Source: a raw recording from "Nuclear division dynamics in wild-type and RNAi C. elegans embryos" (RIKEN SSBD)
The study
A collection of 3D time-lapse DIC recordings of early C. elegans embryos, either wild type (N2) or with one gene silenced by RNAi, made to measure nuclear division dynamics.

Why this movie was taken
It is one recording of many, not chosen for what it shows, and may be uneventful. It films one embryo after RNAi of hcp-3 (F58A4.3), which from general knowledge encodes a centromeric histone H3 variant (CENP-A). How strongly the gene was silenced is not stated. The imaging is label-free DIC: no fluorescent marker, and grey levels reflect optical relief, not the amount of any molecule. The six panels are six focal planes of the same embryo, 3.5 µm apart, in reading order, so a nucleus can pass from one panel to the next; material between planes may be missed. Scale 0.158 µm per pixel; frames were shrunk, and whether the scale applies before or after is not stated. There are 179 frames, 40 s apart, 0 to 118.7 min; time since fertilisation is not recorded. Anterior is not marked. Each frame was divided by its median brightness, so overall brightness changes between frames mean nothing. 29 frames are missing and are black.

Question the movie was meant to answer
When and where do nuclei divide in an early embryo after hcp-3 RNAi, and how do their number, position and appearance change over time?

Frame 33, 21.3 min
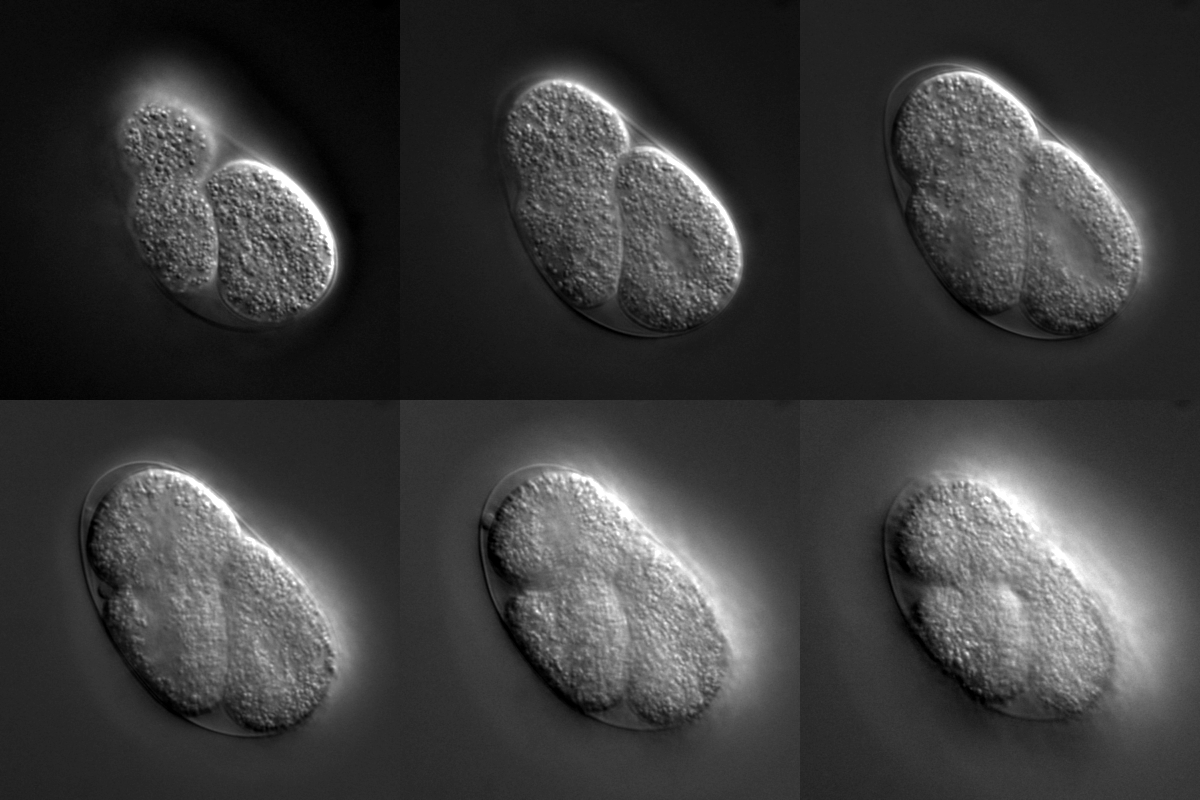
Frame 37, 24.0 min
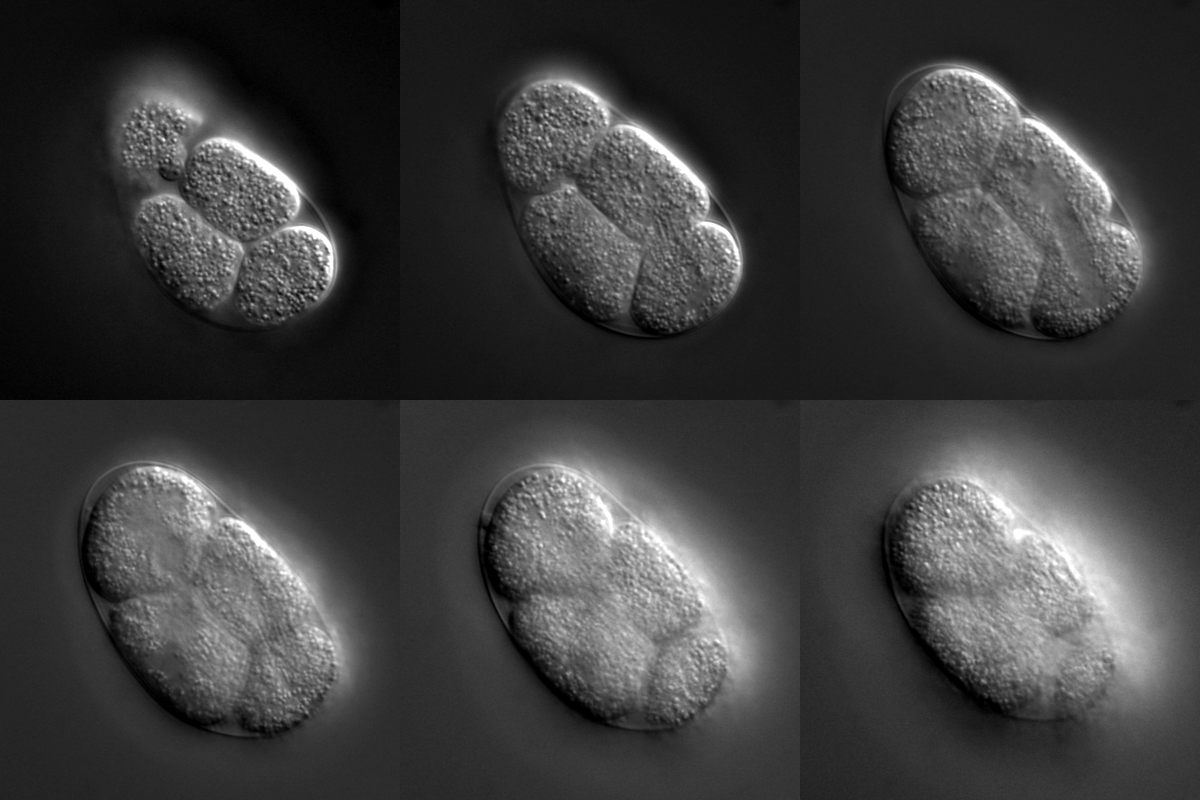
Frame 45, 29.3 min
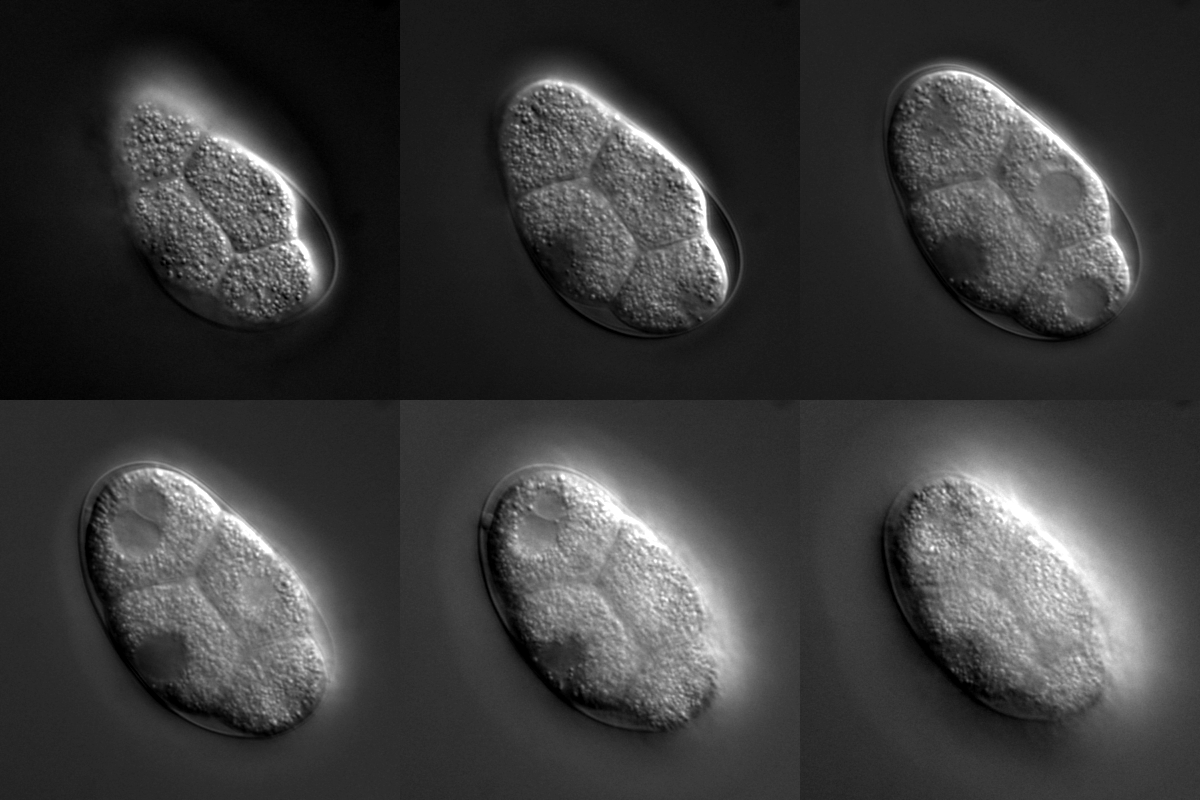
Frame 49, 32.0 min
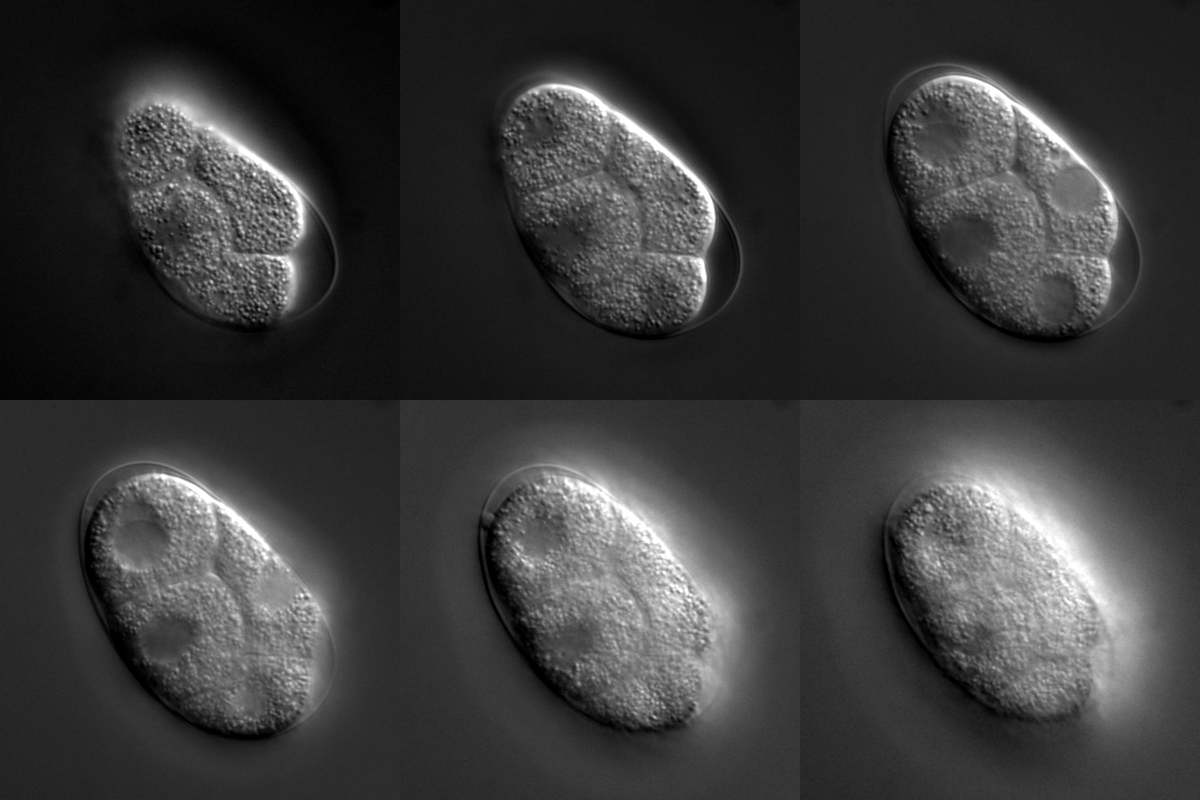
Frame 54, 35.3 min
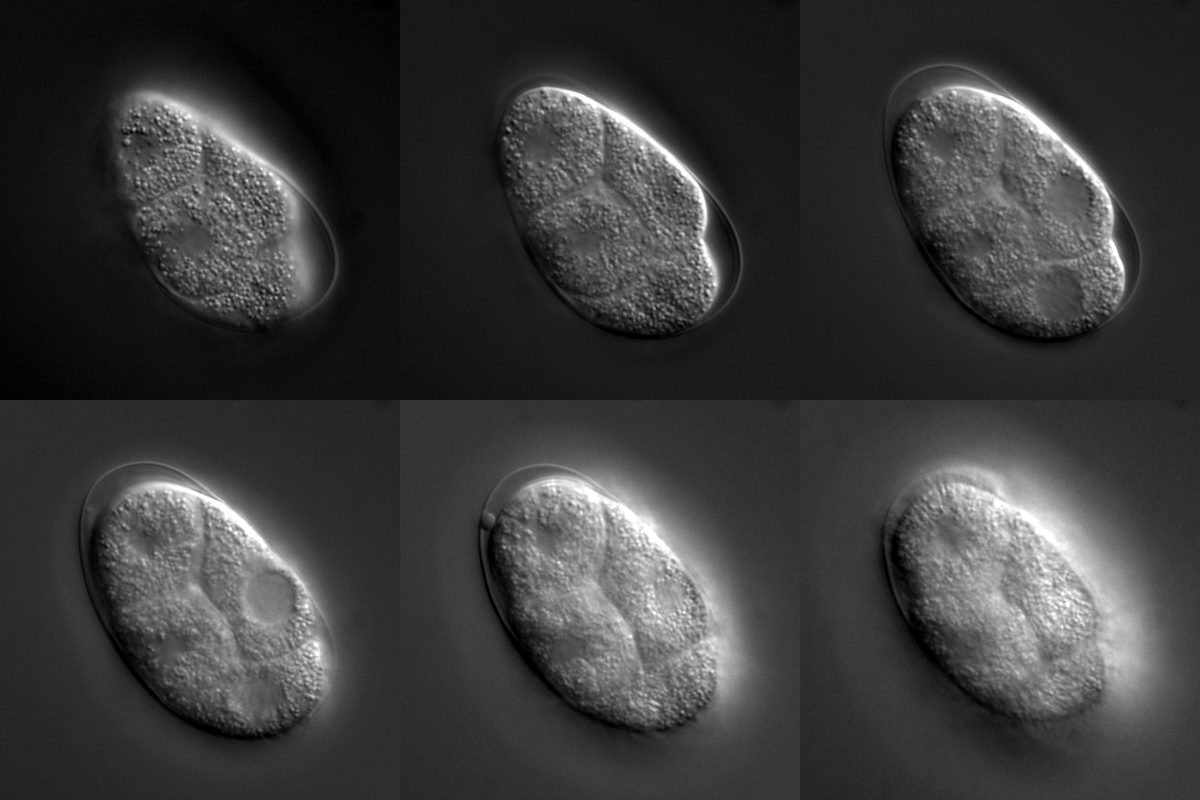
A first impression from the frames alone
ABa re-forms two separate nuclear compartments while its sister and the other two cells show single nuclei. Seen: after AB division, two rounded granule-free areas appear apart in ABa, swell, and by 29.3-30.0 min lie pressed together with a crisp partition and unequal size. ABp has its own nuclear area across a complete boundary, so a binucleate cell from failed AB cytokinesis is unlikely. Known: after CENP-A or kinetochore impairment, chromosomes that do not gather into one anaphase mass can be enclosed separately. Inference: this may be the only visible trace of partial HCP-3 depletion in this embryo. A folded nucleus, an engulfed polar body, or separately wrapped parental chromosome sets are alternatives. The pair is seen once, in one embryo.

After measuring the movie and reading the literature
Centromere-depleted worm embryo: one cell shows two nuclei
In one worm embryo treated to silence a centromere gene, one of its four cells showed two nucleus-like compartments instead of one; the only other treated embryo examined had split nuclei in other cells, and four untreated embryos had none in the frames sampled.

First, what could not be tested: these are label-free DIC recordings with no DNA or envelope marker, no measure of gene silencing and no unrelated-RNAi control. Whether both compartments hold chromosomes, and why they formed, is inferred.

What is seen holds up. In 1 of 4 cells of this embryo, ABa, two nucleus-like compartments are present after the AB division. They look distinct at frames 39-40, touch by 43, and at 45-47 are divided by a thin sharp line across planes 3-5. The outer one is somewhat smaller. The line has gone by frames 51-52, as the next mitosis nears. The earliest frames are less secure: a texture map joins the areas until about frame 45, and wild-type spindle poles give a similar clear zone.

I measured the strongest line inside each nucleus. The ABa partition scored 0.19-0.32, other nuclei of this embryo 0.07-0.10, eight wild-type nuclei 0.07-0.14, and a plainly split nucleus of the second treated embryo 0.34-0.48. The partition discs were placed by hand, and an earlier, poorly centred test did overlap.

In the only other hcp-3 embryo, ABa is single, but P1 has two nuclei, ABp two to three compartments and EMS several. At the four-cell stage none of 16 cells in four wild-type embryos was split in the frames sampled. Two of two treated against none of four is suggestive, with a chance probability of 1 in 15.

The best reading is imperfect chromosome segregation in the AB division, with the chromatin wrapped separately. Against it, no lagging chromatin could be seen in anaphase, and the smaller compartment lies on the outer side. Separate parental genomes are unlikely because AB had one nucleus and that defect affects both cells at the two-cell stage. Polar bodies appear to stay outside as the compartments form. Failed cytokinesis does not fit, since ABp has its own nucleus and boundary. A deeply folded nucleus remains possible. The panels are single planes, so projection cannot have made the line.

The record does not mention the event and no source paper was available. Severe missegregation after CENP-A loss in worm embryos is published; this is a milder case of that kind. The first reader's idea that the pair may be this embryo's only visible trace is not contradicted, as sampled later nuclei look single. A histone and lamin marker filmed through AB anaphase would decide it.

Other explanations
1. One folded or lobed nucleus, about 10%. For: no marker; texture map joins the areas at f39-43. Against: crisp line in planes 3-5; two areas distinct by eye at f39-40.
2. A segregation or envelope error unrelated to hcp-3, about 8%. For: two treated embryos, no unrelated-RNAi control. Against: stronger sibling, 0 of 4 wild types.
3. Separately wrapped parental genomes ('paired nuclei'), about 4%. For: two apposed nuclei with a flat wall. Against: that defect gives two nuclei in each cell of the 2-cell embryo (PMC7544505); AB here had one.
4. Engulfed polar body, about 2%. For: polar bodies lie at this end. Against: one stays at the eggshell through f49; a second is outside to f30, and a small external body, presumed the same, is seen at f37-40 as the compartments form.
5. Spindle-pole clear zone, about 1% for f43-49, plausible for f36-40. Against: no partition line in wild type.
6. Failed AB cytokinesis, under 1%: ABp has its own nucleus and boundary.
7. Image handling, under 1%: the panels are single optical planes, not projections or averages, so nothing was summed. Out-of-focus overlap could blur two depths, but the line persists across f45-47 in neighbouring planes. Per-frame median scaling cannot draw a line in one nucleus and not its neighbours. Black frames hide the onset, not the partition.

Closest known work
Nearest opened: PMC8259991 (passages): germline removal of full-length CENP-A gives severe missegregation in all F1 embryos, and embryos with tail-less CENP-A lack kinetochores at the first division. Same: CENP-A impairment harms segregation in early embryos. Differs: severe, first division, fluorescent markers; here one cell, later, in DIC. What is left as new is only this mild, single-cell example.
PMC7544505 (passages): paired nuclei in each cell at the 2-cell stage when the lamina persists. Similar look; different timing, cells and cause.
PMC11423810 (passages): CSR-1 depletion gives lagging chromosomes and aneuploidy. Similar class, different gene.
PMC8714079 (passages): KNL-2 phosphorylation mutants missegregate; the abstract says CENP-A or KNL-2 depletion causes segregation failure.
PMC2150786 was not available. Earlier hcp-3 RNAi reports of abnormal or multiple nuclei are recalled, not tested here.

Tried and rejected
Texture segmentation joined the compartments at f39-43, so no volumes are given. The first line-profile control overlapped with the partition values; some of its lines missed the nucleus, so it was replaced by the centred test of a check, which was therefore chosen after seeing the first result. A search for an anaphase bridge found nothing readable.

